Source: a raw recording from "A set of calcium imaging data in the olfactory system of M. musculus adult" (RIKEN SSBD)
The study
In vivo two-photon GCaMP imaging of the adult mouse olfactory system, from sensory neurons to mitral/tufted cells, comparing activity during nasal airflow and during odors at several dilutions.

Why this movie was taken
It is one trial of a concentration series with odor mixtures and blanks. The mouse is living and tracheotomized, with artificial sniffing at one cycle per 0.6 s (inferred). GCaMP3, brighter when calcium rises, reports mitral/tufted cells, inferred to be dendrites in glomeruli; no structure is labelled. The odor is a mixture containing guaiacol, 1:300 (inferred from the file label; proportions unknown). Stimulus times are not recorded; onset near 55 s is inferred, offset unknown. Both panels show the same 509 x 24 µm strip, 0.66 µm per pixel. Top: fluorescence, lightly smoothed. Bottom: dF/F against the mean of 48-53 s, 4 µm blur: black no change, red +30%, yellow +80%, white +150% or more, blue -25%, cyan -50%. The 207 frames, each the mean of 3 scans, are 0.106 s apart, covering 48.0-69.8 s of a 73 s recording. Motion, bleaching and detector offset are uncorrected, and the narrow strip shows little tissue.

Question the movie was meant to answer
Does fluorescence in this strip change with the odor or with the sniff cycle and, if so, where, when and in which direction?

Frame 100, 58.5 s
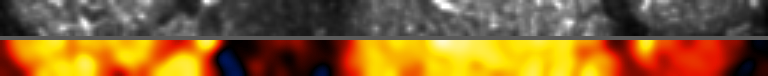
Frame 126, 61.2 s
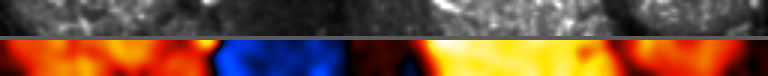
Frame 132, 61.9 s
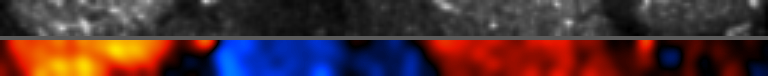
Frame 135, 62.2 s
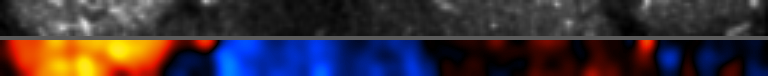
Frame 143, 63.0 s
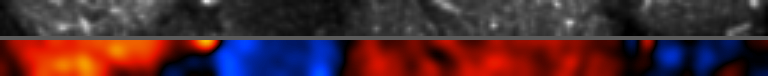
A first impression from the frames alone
The most strongly excited glomerular domain loses its response and sniff rhythm during odor, stays suppressed ~9 s, then returns above baseline. Seen: dF/F averages about +125% near 55.7 s, falls through +43% at 57.5 s to baseline by 58.5 s, and sinks to about -20% while odor still drives its neighbours. The 0.6 s rhythm nearly vanishes, regrows in small steps from about 65 s, and carries the domain to about +12% and +22% at 69.1 and 69.7 s. The notes report that weaker dilutions leave this domain excited and rhythmic. Inference: depolarization block or adaptation of sensory neurons would remove both odor drive and resting airflow drive; strong presynaptic inhibition could do the same. Bleaching cannot explain a recovery above baseline.

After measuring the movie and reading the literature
Strong odor silences the most excited glomerulus
In one mouse, the spot in the smell-processing brain area that responded most strongly to odor fell silent while the odor was still on in both of two concentrated-odor trials, losing its sniff rhythm for several seconds before recovering, but stayed excited and rhythmic in both of two weak-odor trials.

What cannot be tested comes first: no sensory-axon, glutamate or drug data exist here, so the cause of the event is inference.

The event is real. At guaiacol mixture 1:300, domain A rises to +273% at 55.8 s, then collapses: half gone by 57.3 s, below baseline at 58.6 s, minimum -47% at 62.2 s. Its neighbours meanwhile average 67-140% above baseline and still pulse with each sniff, although B is itself declining. A's rhythm falls from about 0.14 to a level indistinguishable from noise at 60.3-62.1 s, is detectable again by 62.4-64.2 s and reaches 0.147 at 68.4 s. The final overshoot (+22%) is weak and cut off by the clip. The reader's percentages were too small because the colour panel clips.

Processing is an unlikely source. I measured the lightly smoothed gray panel, not the blurred dF/F panel. Averaging three scans leaves over five frames per sniff. Registration is stable, an unclipped interior agrees and another baseline window gives the same result. The excerpt hides how far A finally rises.

Counts: A collapses during odor in 2 of 2 concentrated trials (the other is acetophenone 1:100), 0 of 2 weak trials and 0 of 1 blank. Across domains, joint loss of fluorescence and rhythm during odor occurs in 3 of 24 odor domain-trials, all in concentrated trials, and 0 of 6 blank ones. A is also the domain most responsive to the weakest dose (+308%, next B +110%).

Much speaks against a simple account. After odor, R is silenced by both weak guaiacol doses, more deeply after 1:2700 than after 1:300. B ends silent after weak guaiacol but above baseline after 1:300. R, nearly as responsive as B, never collapses during odor. In both weak trials A dips near 62.0 s and rebounds, which odor clearance does not explain. The change of sign with dose therefore holds for 1 of 6 domains and is not ordered by sensitivity.

I still favour failing sensory input in an over-driven glomerulus, at about 50%, with presynaptic or intraglomerular inhibition at 33%. The nearest paper opened, PMC8059884, shows glutamate input adapting more at higher concentration and suppression accompanied by reduced glutamate; PMC7198493 shows seconds-long silencing, but needs OMP loss. PMC11908152 and PMC8474650 support bulbar mechanisms. What remains new is narrow: one domain's loss and regrowth of the resting airflow rhythm after strong odor, beside rhythmic excitation after weak odor. One mouse, one trial per condition, unknown trial order, inferred stimulus times; the source paper was not reachable.

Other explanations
Presynaptic (GABA-B/D2) or intraglomerular inhibition, about 33%, raised on recheck. For: could remove odor and airflow drive together; suppression without rhythm also follows weak odor in R and B; the dip at 62.0 s is fast. Against: other strongly driven domains (C, L) keep their rhythm, and the loss outlasts the odor by about 7 s. No sensory axons imaged, so not excluded.
Lateral inhibition from neighbouring glomeruli, about 10%. For: L stays active through the suppression in both concentrated trials. Against: A begins to fall while it is the most active domain, and suppression persists after C and R have fallen back.
Depolarization block or calcium-channel inactivation in the mitral/tufted cells, about 5%. Block should leave calcium high; here it falls below rest.
Depth shift, bleaching or detector problem, about 2%. Against: stable registration, only some domains affected, recovery, 0 of 6 domains in the blank, same course in two trials.

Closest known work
Nearest: PMC8059884 (passages read). Same: glutamate input onto mitral/tufted dendrites adapts more at higher concentration; biphasic responses in 3.5% of glomerulus-odor pairs; mitral/tufted suppression usually comes with reduced glutamate. Left as new: in one domain, a collapse during strong odor that also removes the resting airflow rhythm and its gradual regrowth, beside rhythmic excitation after weak odor. I saw no such case in the passages read.
PMC7198493 (passages read): sensory neurons lacking OMP burst, are silenced for several seconds (4.7 s after a puff) and lose mechanical responses. Differs: it needs OMP loss; heterozygotes keep firing.
PMC11908152 (passages read): increase-then-decrease dose curves, greater in sensitive mitral/tufted glomeruli. Differs: response size, described as not rapid adaptation, and explained by inhibition.
PMC4585128 (passages read): habituation reflects reduced peripheral input; cites Lecoq 2009 for fast peripheral adaptation at high concentration. Differs: 30 s odor, minutes of recovery.
PMC6666444 (Lecoq 2009): tried, not in the collection; it may hold the closest result.
PMC8474650 (passages read): output adapts more than input, and some output glomeruli show on-off or polarity-changing responses not seen in input; supports the bulbar rival.
PMC13066794 (passages read): inverted OFF responses in mitral/tufted glomeruli; covers post-odor suppression in general; no concentration series.
PMC13116878 (passages read): airflow contributes to basal glomerular activity.
PMC5890244 (passages read): sister mitral/tufted cells respond stereotypically to the strongest ligand across concentrations.

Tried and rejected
- Lateral or depth motion: best shift (0,0) in every 1:300 window.
- Bleaching or global dimming: right-edge rod stable and A back near baseline by the end.
- Display clipping as cause: 1.5% of A's pixels clip at the peak, none at the floor; unclipped interior agrees.
- Choice of baseline window: a 53-54.9 s baseline gives the same result.
- Sniffing stopped: during odor every domain but A keeps its rhythm in Gua 1:300, and L and C keep it afterwards.
- Spontaneous waxing and waning: in the blank A keeps 69-118% of its rhythm.
- Withdrawn on recheck: that a residual rhythm always exceeds noise; that domains are silenced in order of sensitivity, because R and B do not fit.
- A Gua 1:900 trial was asked for but is not in the list.

